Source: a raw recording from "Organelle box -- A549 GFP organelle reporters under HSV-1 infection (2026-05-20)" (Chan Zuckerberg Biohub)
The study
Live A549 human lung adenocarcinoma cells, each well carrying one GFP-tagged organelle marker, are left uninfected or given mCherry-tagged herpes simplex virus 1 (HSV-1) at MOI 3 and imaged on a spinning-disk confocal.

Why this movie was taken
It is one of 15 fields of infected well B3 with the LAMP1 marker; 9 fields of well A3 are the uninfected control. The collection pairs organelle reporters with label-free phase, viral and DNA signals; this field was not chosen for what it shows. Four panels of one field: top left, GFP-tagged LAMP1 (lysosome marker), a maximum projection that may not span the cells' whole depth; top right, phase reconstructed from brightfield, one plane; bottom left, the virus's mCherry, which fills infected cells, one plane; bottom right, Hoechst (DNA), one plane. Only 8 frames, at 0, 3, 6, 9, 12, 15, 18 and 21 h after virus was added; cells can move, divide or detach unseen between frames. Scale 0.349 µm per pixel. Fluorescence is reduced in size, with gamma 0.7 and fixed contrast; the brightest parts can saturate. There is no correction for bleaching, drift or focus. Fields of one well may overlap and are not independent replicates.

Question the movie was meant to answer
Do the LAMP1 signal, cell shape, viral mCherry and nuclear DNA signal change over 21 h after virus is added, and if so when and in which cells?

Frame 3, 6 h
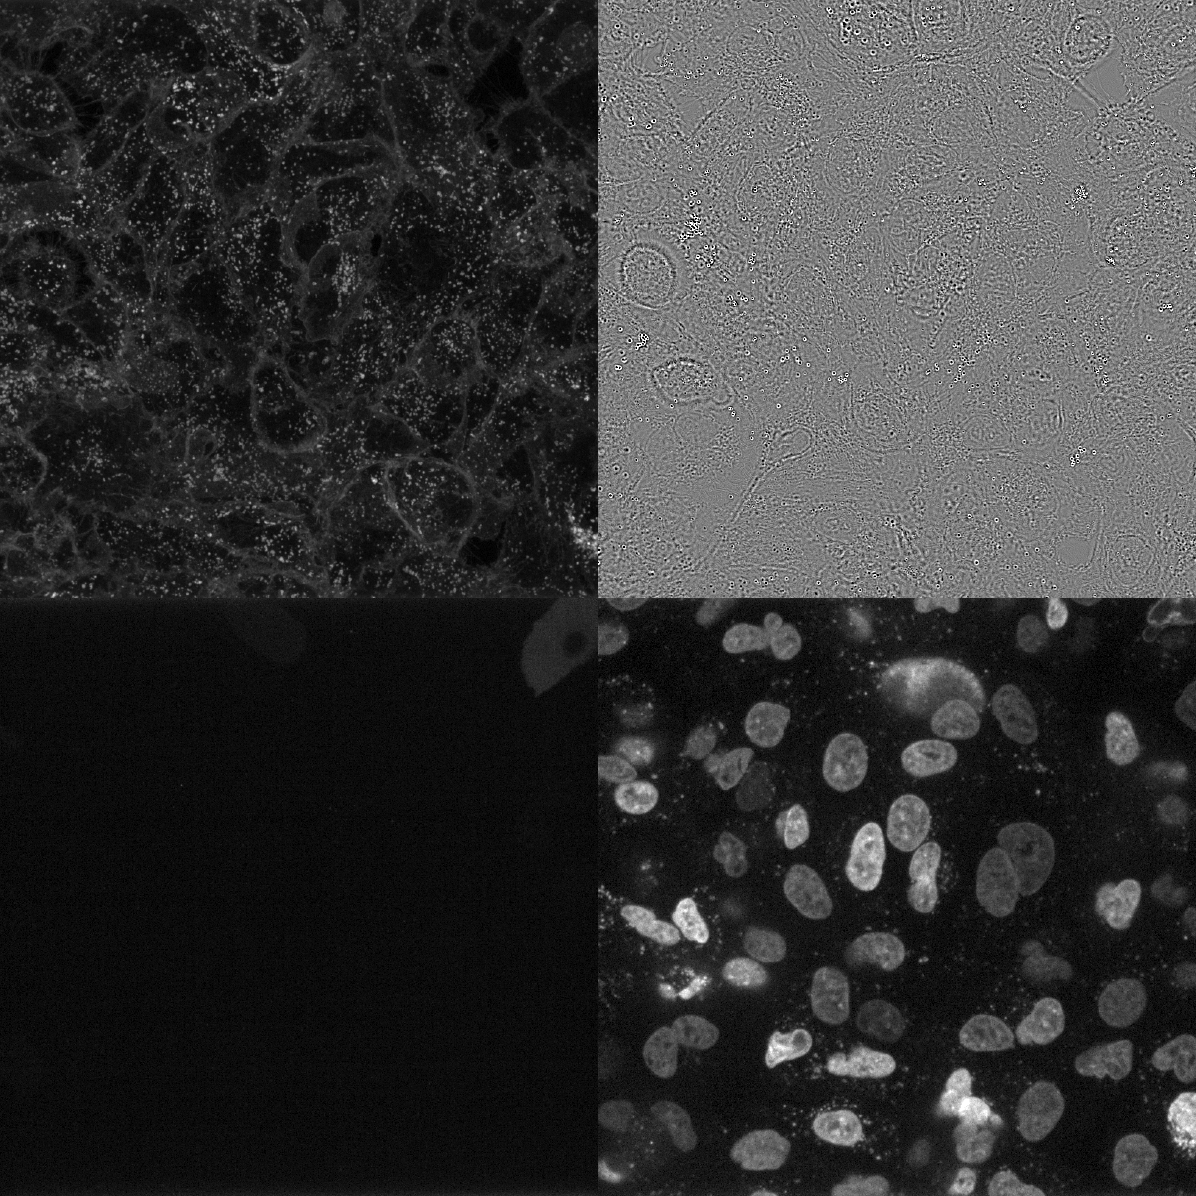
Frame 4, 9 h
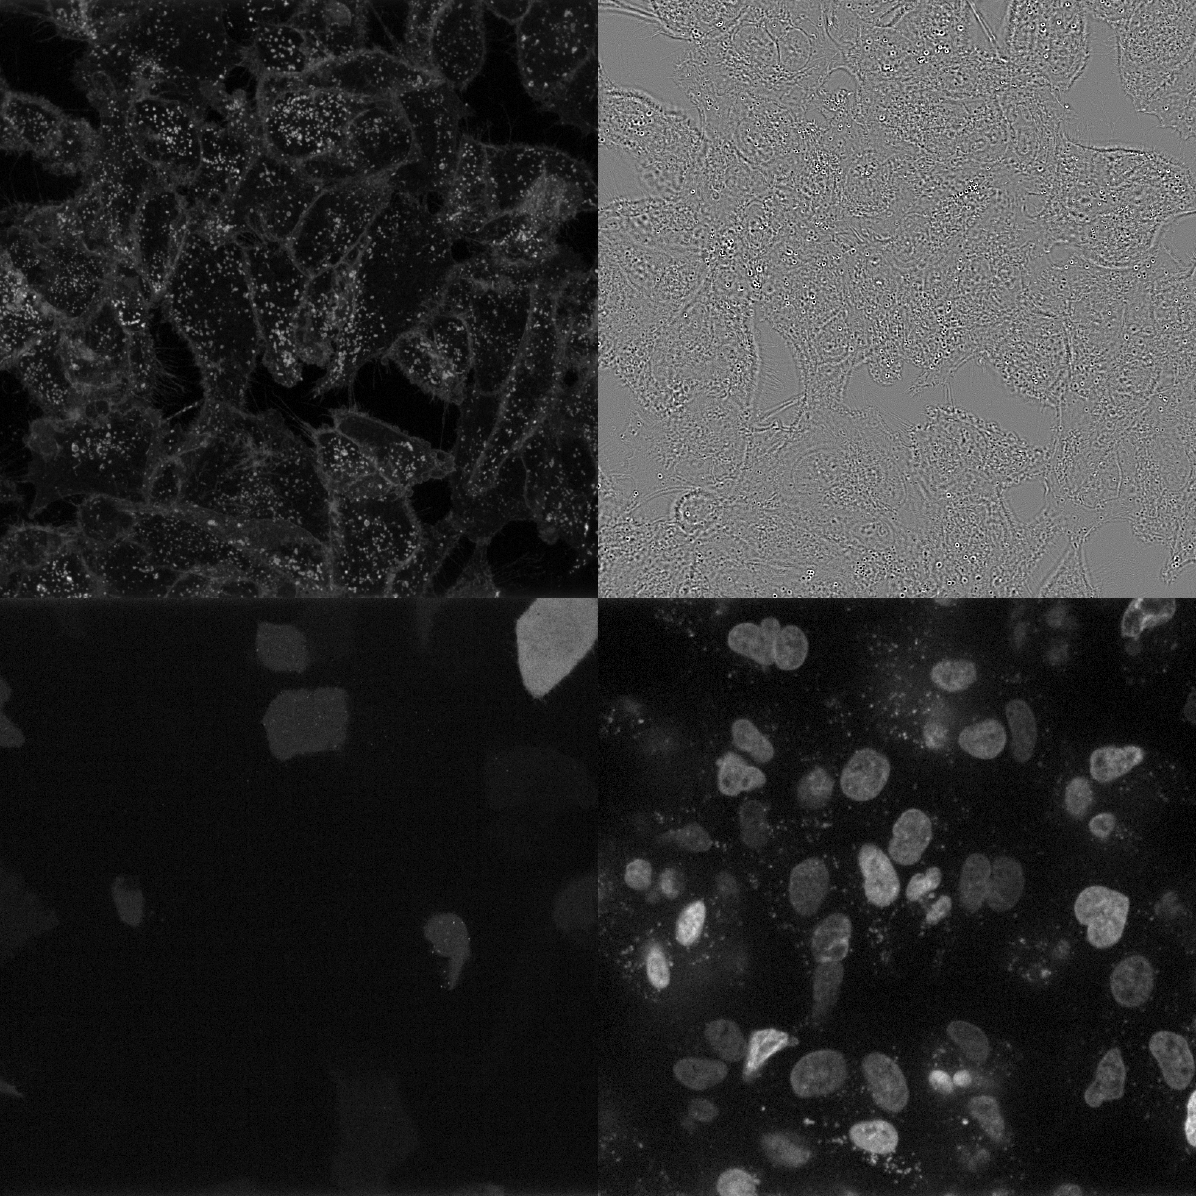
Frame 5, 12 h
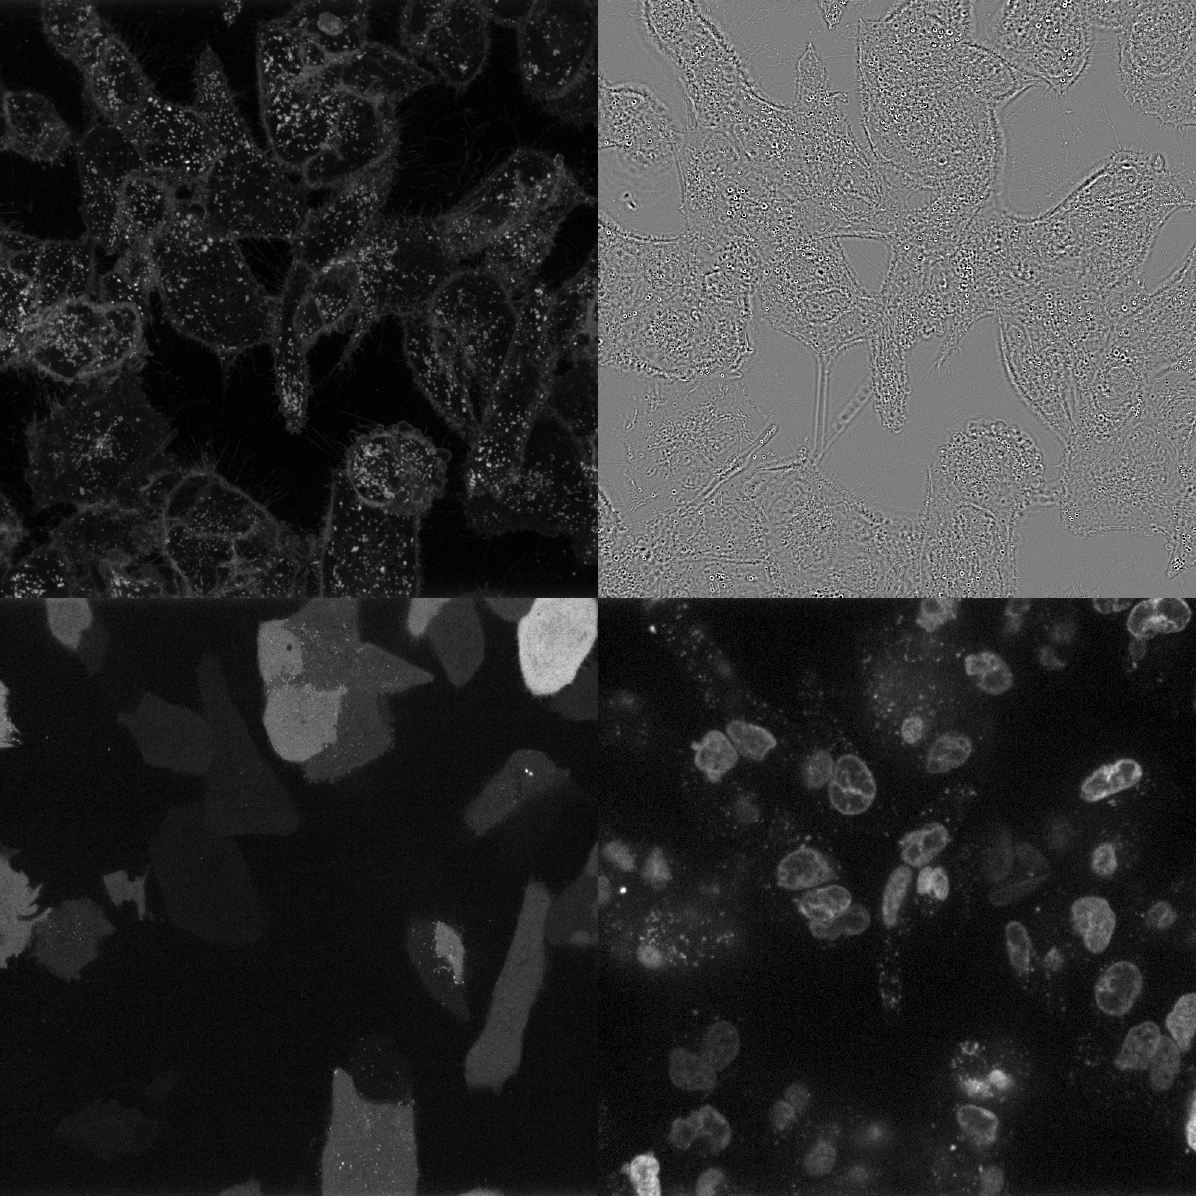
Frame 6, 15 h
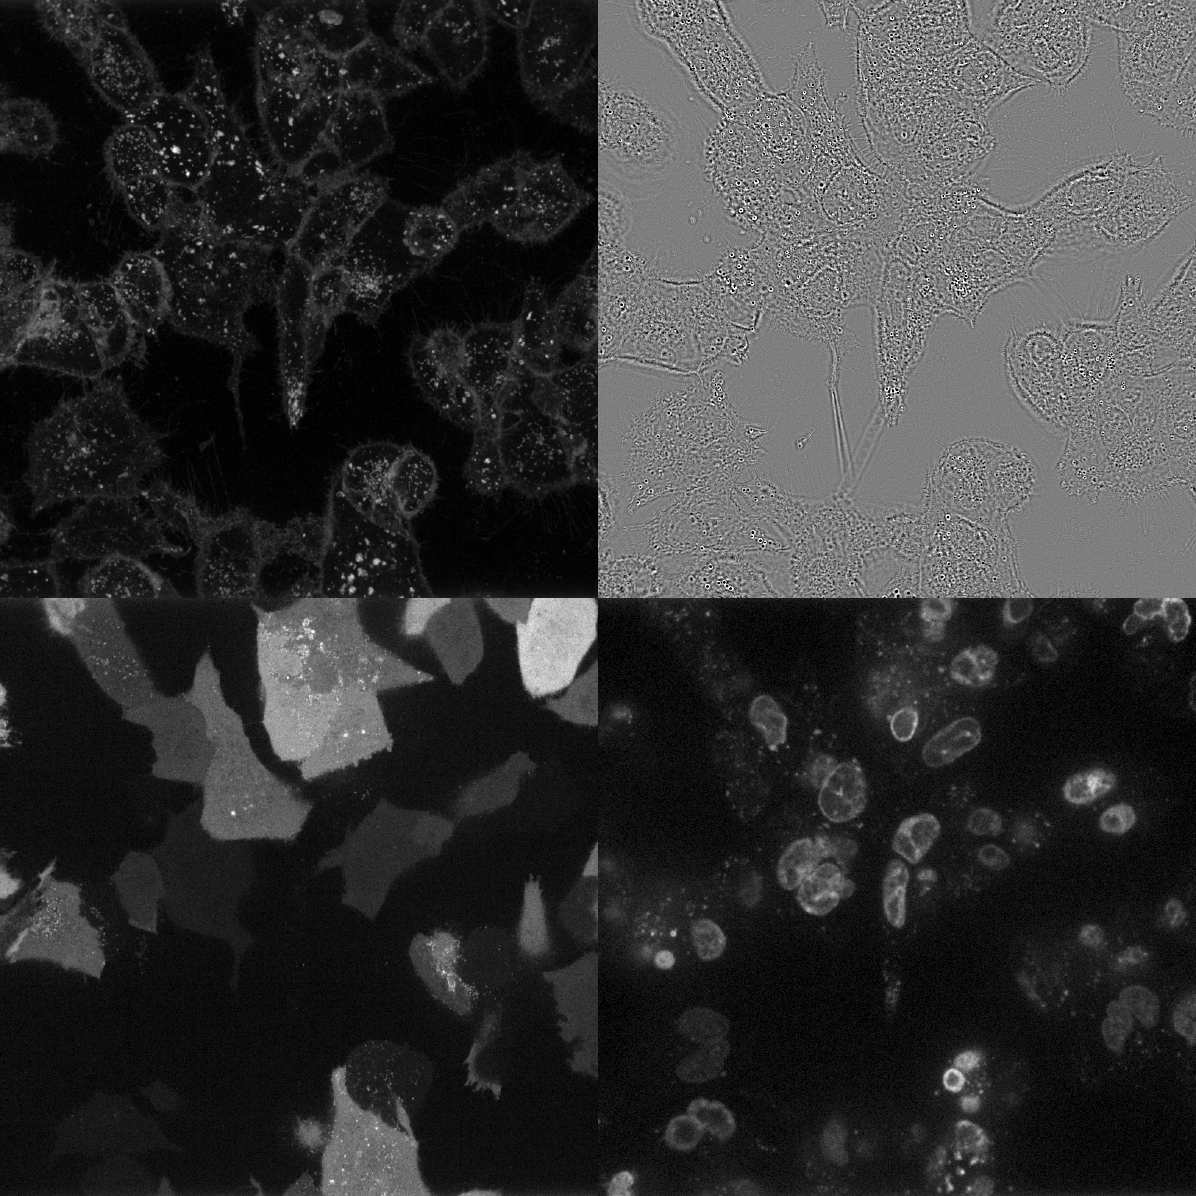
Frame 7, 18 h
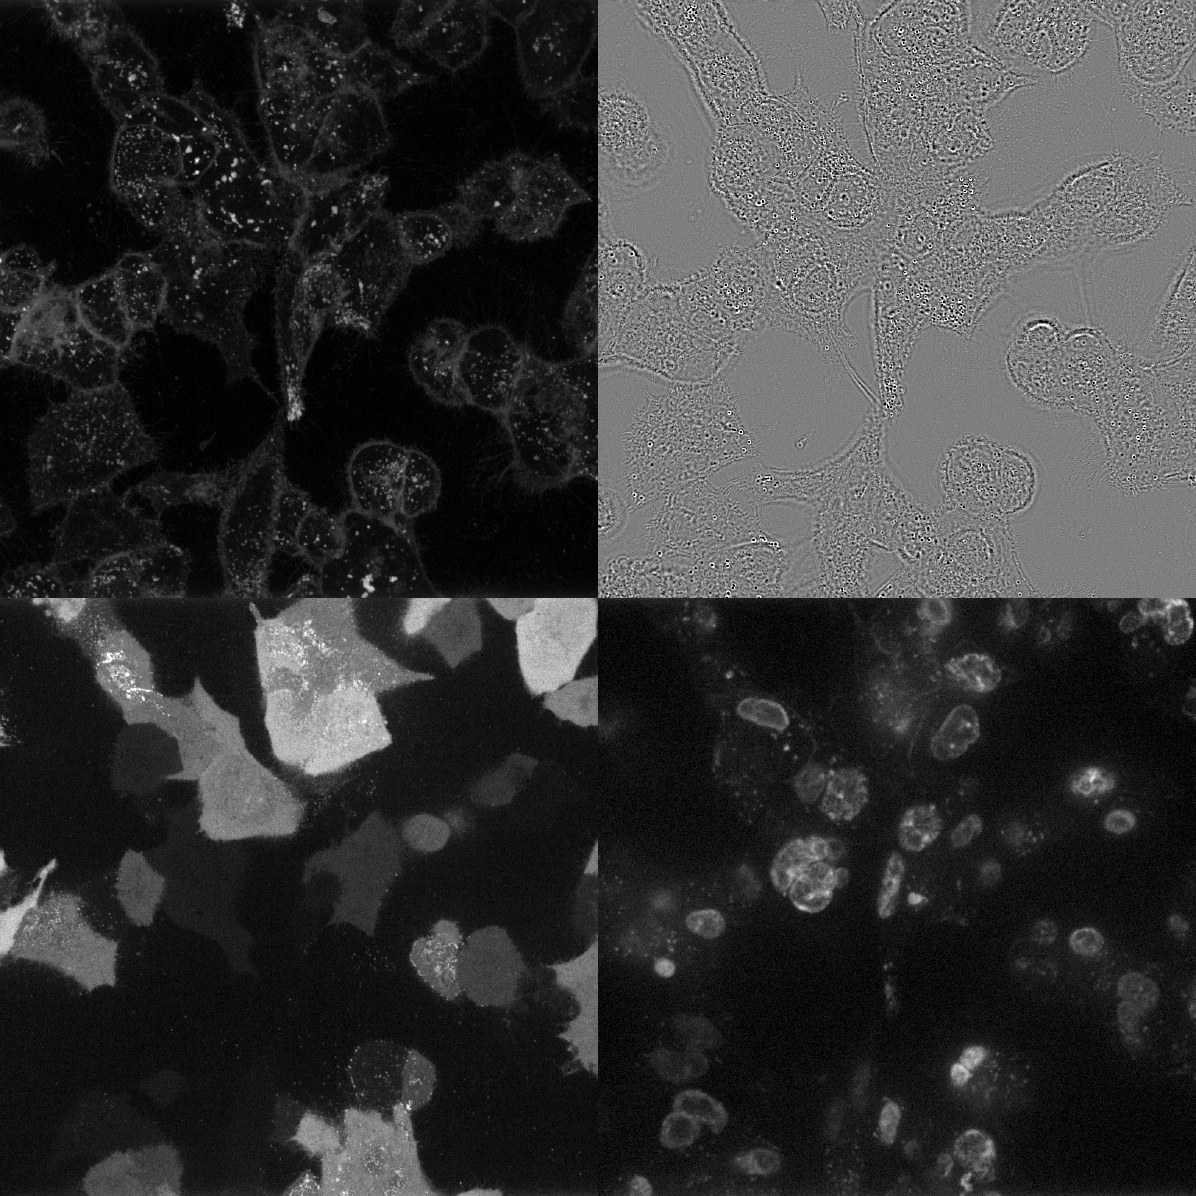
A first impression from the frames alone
Sheet retraction is collective and early, while viral mCherry starts cell by cell. Gaps open by 6 h, when only two cells have detectable mCherry, and by 9 h many dark cells have withdrawn. The near-synchronous loss of spreading contrasts with a reporter onset spread over more than 12 h. Tegument or immediate-early proteins, a soluble factor in the inoculum, or mechanical failure transmitted from a few cells could each drive it. Uninfected fields do not show it according to the notes, but they come from one sparser well.

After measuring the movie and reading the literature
Infected sheet opens around red and dark cells
In one herpes-infected well a full sheet of lung cells pulls apart from about 6 to 9 hours, when many cells beside the gaps do not yet show the virus's red marker, but the gaps lie nearer red cells than chance, and the well opens and turns red over the same hours.

First, what could not be tested: these files hold no immediate-early reporter, no virus-free or inactivated inoculum, no frames closer than 3 h and only one well per condition. The cause of retraction is therefore inference.

What is seen is that the sheet opens. The main field is closed at 0 and 3 h, has small gaps at 6 h (0.5% of area) and loses 8.5, 22 and 33% by 9, 12 and 15 h. Phase agrees. It repeats in 3 of 3 other infected fields and in 0 of 2 controls, whose holes close; one control reaches infected-field nuclear counts without opening.

Many cells beside the gaps are dark, as the first reader said: 31 of 40 nuclei near gaps at 6 h and 59 of 107 at 9 h in four fields, but in the main field only 9 of 20 at 9 h. Darkness is read from one plane and may include weak or out-of-plane signal.

Two measurements go against the claimed mismatch. First, gaps and red area rise together: half-maximum at 9.7-11.4 h and 10.4-11.2 h, with similar spreads. Second, gaps are not placed without regard to red cells. Nuclei near gaps were red in 5 of 40 cases at 6 h against 2 of 180 farther away; at 9 h, 41 of 107 against 20 of 78, which is borderline. At 9 h 47 of 67 gaps lay within 20 px of red cells, closer than chance in 4 of 4 fields; at 6 h 7 of 27, clear in one field. A coarser rim-pixel test had shown no such link, so the association is moderate and its P values optimistic.

My reading is ordinary cytopathic retraction, mostly of cells already infected but below detection. In its favour, 134 of 137 nuclei counted at 21 h were red; against leaning on this, 235 nuclei had been counted at 3 h, so it describes survivors, and secondary infection is possible. Nuclear margination was absent from dark nuclei at 6 and 9 h, and nearly so from red ones at 9 h, so it decides nothing. Texture and size differences are confounded. Pulling of uninfected neighbours predicts the same gap placement and stays open.

The nearest paper I opened reports HSV-1 cytopathic change from 8-10 h in HeLa. Staggered mCherry onset and altered neighbours are also published. What remains new is a count of dark and red cells beside first gaps in one A549 well, a modest addition. The record does not report it.

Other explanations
1. Uninfected dark neighbours pulled, or left exposed, by a few infected cells, 20%. For: gaps lie near red cells, which this predicts as well as the best explanation does; changed uninfected neighbours are published. Against: almost all surviving nuclei become red, not decisive. Would need an immediate-early marker.
2. Incoming-virion effect without new gene expression, 6%. Against: no gap at 3 h in four fields, and red enrichment near gaps. Delayed action untested.
3. Soluble factor, medium or handling, 5%. For: one well per condition; no mock inoculum described. Against: no effect by 3 h and red enrichment near gaps.
4. Density alone, 2%. A_3_3 reaches 62-70 nuclei at 15-21 h, like infected fields at 0 h (64-71), with at most 0.1% gap; time spent confluent not matched.
5. Measurement artefact, 2% for the gaps (two channels agree; a GFP maximum projection tends to hide gaps rather than create them). For 'dark' this is larger and not priced: mCherry is one plane, thin lamellae and weak signal can fall below threshold, and nuclei are only those detected in one plane. Gamma was inverted before measuring and lies far from saturation at these low levels.

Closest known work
Nearest: PMC6249643 (opened, passages): HSV-1-GFP with a CMV-promoter reporter in HeLa, MOI 10, cytopathic change from 8-10 h by label-free imaging. Same: timing of shape change. Differs: cell line, no comparison of shape change with each cell's reporter onset in the passages read. Left as new: only the count of reporter-dark and red cells beside first gaps in a confluent A549 sheet.
PMC5671993 (opened, passages): mCherry-NLS HSV-1 in Vero, MOI 5; onset differs by more than 3 h between cells, mostly 100-300 min. Same: staggered reporter. Differs: earlier, immediate-early promoter, shape not related to onset in passages read.
PMC10374626 (opened, passages): fixed-cell HSV-1 time course; reorganisation from 6 h and altered uninfected neighbours. Differs: no live retraction.
PMC5676043 (opened, passages): live single-cell HSV-1 reporter heterogeneity. Differs: no sheet retraction in passages read.
PMC5215335 (opened, passages): pUL7-pUL51 stabilises focal adhesions; mutants round faster. Possible mechanism only.
PMC2882321 (abstract only): ICP0 dismantles microtubules.

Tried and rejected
First phase threshold found no gaps even in visibly gapped controls; reset against those controls. Phase mask undercounts at 18-21 h because debris breaks it up, so GFP mask used for time courses. mCherry threshold 4 gave 8-23% false positives in controls, and the rim/vacated tests with it showed no red enrichment; threshold 8, nucleus counts and gap-distance tests then did show enrichment, so my first conclusion that red cells and gaps were spatially unrelated is withdrawn. Lower red share of vacated ground at 9-12 h (4-7% against 27-42% kept) could mean dark cells retreat more or that thin edges read as dark; not used as proof. Margination and texture cannot settle infection of dark cells. No cell tracking at 3-h spacing.

